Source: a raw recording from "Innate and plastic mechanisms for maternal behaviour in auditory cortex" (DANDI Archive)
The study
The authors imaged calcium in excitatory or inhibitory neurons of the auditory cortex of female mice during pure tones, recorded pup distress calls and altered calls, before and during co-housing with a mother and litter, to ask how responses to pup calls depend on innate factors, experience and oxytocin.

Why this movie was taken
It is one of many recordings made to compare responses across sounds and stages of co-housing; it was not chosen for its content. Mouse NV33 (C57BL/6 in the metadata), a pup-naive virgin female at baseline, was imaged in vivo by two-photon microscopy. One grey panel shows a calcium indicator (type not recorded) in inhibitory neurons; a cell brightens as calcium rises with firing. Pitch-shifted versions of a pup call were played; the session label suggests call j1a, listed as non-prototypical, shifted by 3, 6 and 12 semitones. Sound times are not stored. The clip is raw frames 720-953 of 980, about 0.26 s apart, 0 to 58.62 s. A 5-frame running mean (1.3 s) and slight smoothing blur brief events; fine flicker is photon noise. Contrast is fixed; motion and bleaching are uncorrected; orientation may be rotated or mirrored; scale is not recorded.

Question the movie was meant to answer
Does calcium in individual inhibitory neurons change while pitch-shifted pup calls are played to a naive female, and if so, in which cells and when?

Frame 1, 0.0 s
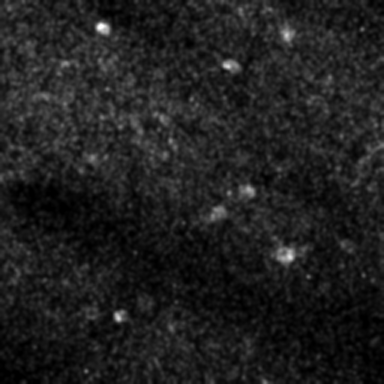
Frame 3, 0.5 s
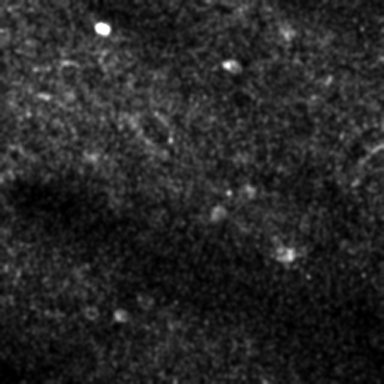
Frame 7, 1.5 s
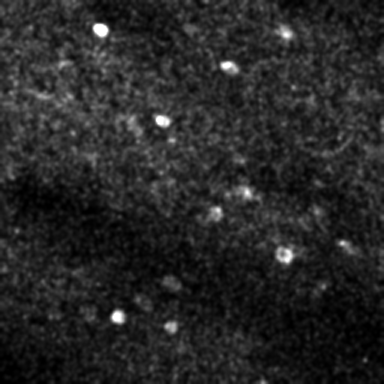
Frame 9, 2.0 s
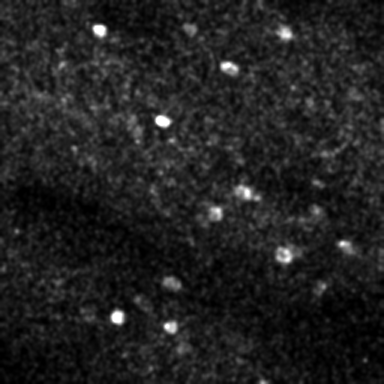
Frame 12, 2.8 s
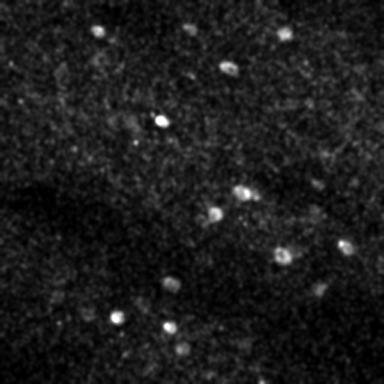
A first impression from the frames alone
The six waves look partly like a three-wave sequence played twice, about 30.6 s apart. Seen: waves 1 (1 s) and 4 (31 s) share the strongest neuropil gain, a saturated upper-edge cell, then a delayed saturated compact soma. They also share late emergence of a faint soma near the upper edge, the soma beyond the large cell, and faint lower somata. Waves 3 (21 s) and 6 (52 s) share an upper-edge gain without a saturated compact soma, a diagonal strand, a brighter elongated neighbour, a dimmed upper member of the pair, and a large-cell gain. Waves 2 and 5 match poorly: the lower neuron answers only wave 2, and the compact soma is strong only in wave 5. The background names three shifts (3, 6 and 12 semitones), so a repeating order of three pitches would produce this pattern. That link is inference, because order and sound times are not stored. Alternatives are a repeating depth excursion, slow arousal, or chance among only six waves. The notes treat wave-to-wave variation as unexplained.

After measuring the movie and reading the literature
Response size repeats every third sound
In recordings from two mice that had never met pups, the overall glow of hearing cortex around inhibitory cells tended to return to a similar size every third sound slot, as expected if three pitch-shifted calls were looped in fixed order, but the pattern was weakest in the movie where it was first noticed and the individual cells did not repeat reliably.

The playback list, the full 980 frames and a depth measure were unavailable, so the decisive tests could not be run. A test that could be run, whether individual cells repeat across movies, came out negative.

Auditory cortex of this pup-naive female brightens in about six waves, 10.24 s apart. The first reader saw a three-wave sequence played twice. In this clip the evidence is thin: 1 of 3 wave pairs matches closely in neuropil size (0.45 and 0.45 dF/F), wave 6 is three times wave 3, and 3 of 6 waves have their three-apart partner as nearest in size. Wave 5 vanishes from the neuropil with a local baseline.

The other movies support a narrower claim. In three further pitch-shift recordings, one from this mouse and two from another, the nearest-size slot was the three-apart partner in 11 of 14 slots, against 1 of 12 in two recordings with six different calls (8 of 14 and 0 of 12 with local baselines). Combined exact p without the main clip was 0.0006, 0.0074 with local baselines and 0.0015 after motion regression. Periods two and four failed. Uncorrected pixel values give the same result, and a running mean of at most 7 frames cannot create similarity 120 frames apart.

Evidence against also stands. Only 3 of 10 lag-3 pairs agree within 0.5 SD, though only 3 of 40 other pairs do. The second mouse alone gives p = 0.10 with local baselines. A longer window with local baseline fails (p = 0.15). The weakest third of slots is the same in both control movies (p = 0.076), and controls differ in housing stage as well as sounds. There are two mice.

The cellular claim is not supported. Some resemblances are real, such as the delayed compact soma in waves 1 and 4 and the dimmed pair member in waves 3 and 6. But the lower neuron fires in wave 1 and hardly in wave 4, and over 23 hand-placed somata pairs 1-4 and 2-5 correlate near zero. With the 12 brightest somata, lag-3 pairs were positive in 2 of 7 cases outside this movie (p = 0.42), and regression made it worse (p = 0.94). With so few repeats, this may be low power rather than true variability.

I infer a fixed loop of three sounds, 80% likely. Whether tuning, arousal or small movements set the sizes is untested; sound-specific movements shape visual cortex in PMC9905016. The source paper could not be opened and its Methods may simply state the order. What remains new is a probable schedule for these four excerpts, useful because sound times are missing, and little biology beyond that.

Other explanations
1. Chance among few waves: viable for the main clip (rank 2-4 of 15). Unlikely for size across movies (p = 0.0006-0.0074 without main), but only two mice. About 8%.
2. Motion or depth: sideways displacement in the main clip is 2.4 and 1.8 px at waves 1 and 6 and 0.55 px at wave 4, so it does not follow the pairing; the other pitch movies stay at or below 0.80 px. Period 3 in neuropil survives motion regression, but main drops to 1 of 6 nearest partners, and cell similarities may be motion or depth (displacement explains 2-48% of soma variance). Depth is untested. About 5% for neuropil size; a serious rival for the cells.
3. A three-beat rhythm not tied to pitch: controls show no significant period 3 (p = 0.32), but also have smallest remainder-2 slots, and differ in housing stage as well as sounds. About 5%.
4. Light leak or electronic pickup: change scales with local tissue brightness and is smallest in the darkest tissue. About 2%.
Within the favoured loop explanation, sound-specific arousal or small movements rather than auditory tuning may set the sizes; untested, as no behaviour is available (about 30% as a contributor).

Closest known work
Nearest opened: PMC9905016: sound-evoked activity in mouse visual cortex is low-dimensional, specific to each sound, stereotyped across trials and mice, and predicted by small movements. Same: one overall, sound-dependent response size. Differs: visual cortex, electrophysiology, known sounds, filmed behaviour.
PMC12685297 (opened): states that repeated identical sounds engage differing ensembles in auditory cortex. Same: variable cells. Differs: tones, mostly presumed excitatory cells, optogenetics.
PMC5830453 (opened at passages): auditory-cortex neurons and pup calls including altered variants; electrophysiology of tagged cells.
PMC8387235 (opened at passages): pup-call responses in virgin auditory cortex; no pitch-shift playback in the passages read.
PMC11538960 (opened at passages): two-photon vocalization responses during development; no three-sound loop in passages read.
LEFT AS NEW: only the likely three-sound loop and slot phase of these four excerpts, and a tentative consistent ranking of neuropil size. That different sounds evoke different response sizes is ordinary.

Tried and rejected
Loose ROIs (61-95 per movie, mostly neuropil grain) gave rank 1 of 15 in main but not elsewhere. A 26-ROI list still contained neuropil; its 1-4 correlation of 0.49 fell to -0.04 with hand-placed somata. Strict somata gave no cell repetition outside main; 884 had 0 of 2 positive pairs in every complete setting printed (the last lines were cut off). Fine neuropil maps ranked 4, 3, 5 in the other pitch movies. Neuropil windows and baselines were varied; the 2-18 local version failed. Period 6 is untestable in the six-call clips. Corrected from the first draft: all six movies were said to share onset phase (1064 does not cleanly); large responses outside main come with 0.12-0.69 px displacement, not 0.65; 'independent' movies include one from the same mouse.
PROCESSING: the 5- or 7-frame running mean spreads brightness over at most 7 frames and cannot create similarity 120 frames apart. Fixed contrast and gamma do not create it either: uncorrected 8-bit means give the same p values (0.0004, 0.0006), with about 1% of pixels at zero and 0.025% at 255. Excerpting could matter: each movie shows 2-3 lag-3 pairs, the main clip starts inside wave 1 so that wave has no true baseline, and partial edge slots were excluded in 884 and 814. Single-plane imaging could turn depth shifts into apparent cell changes.

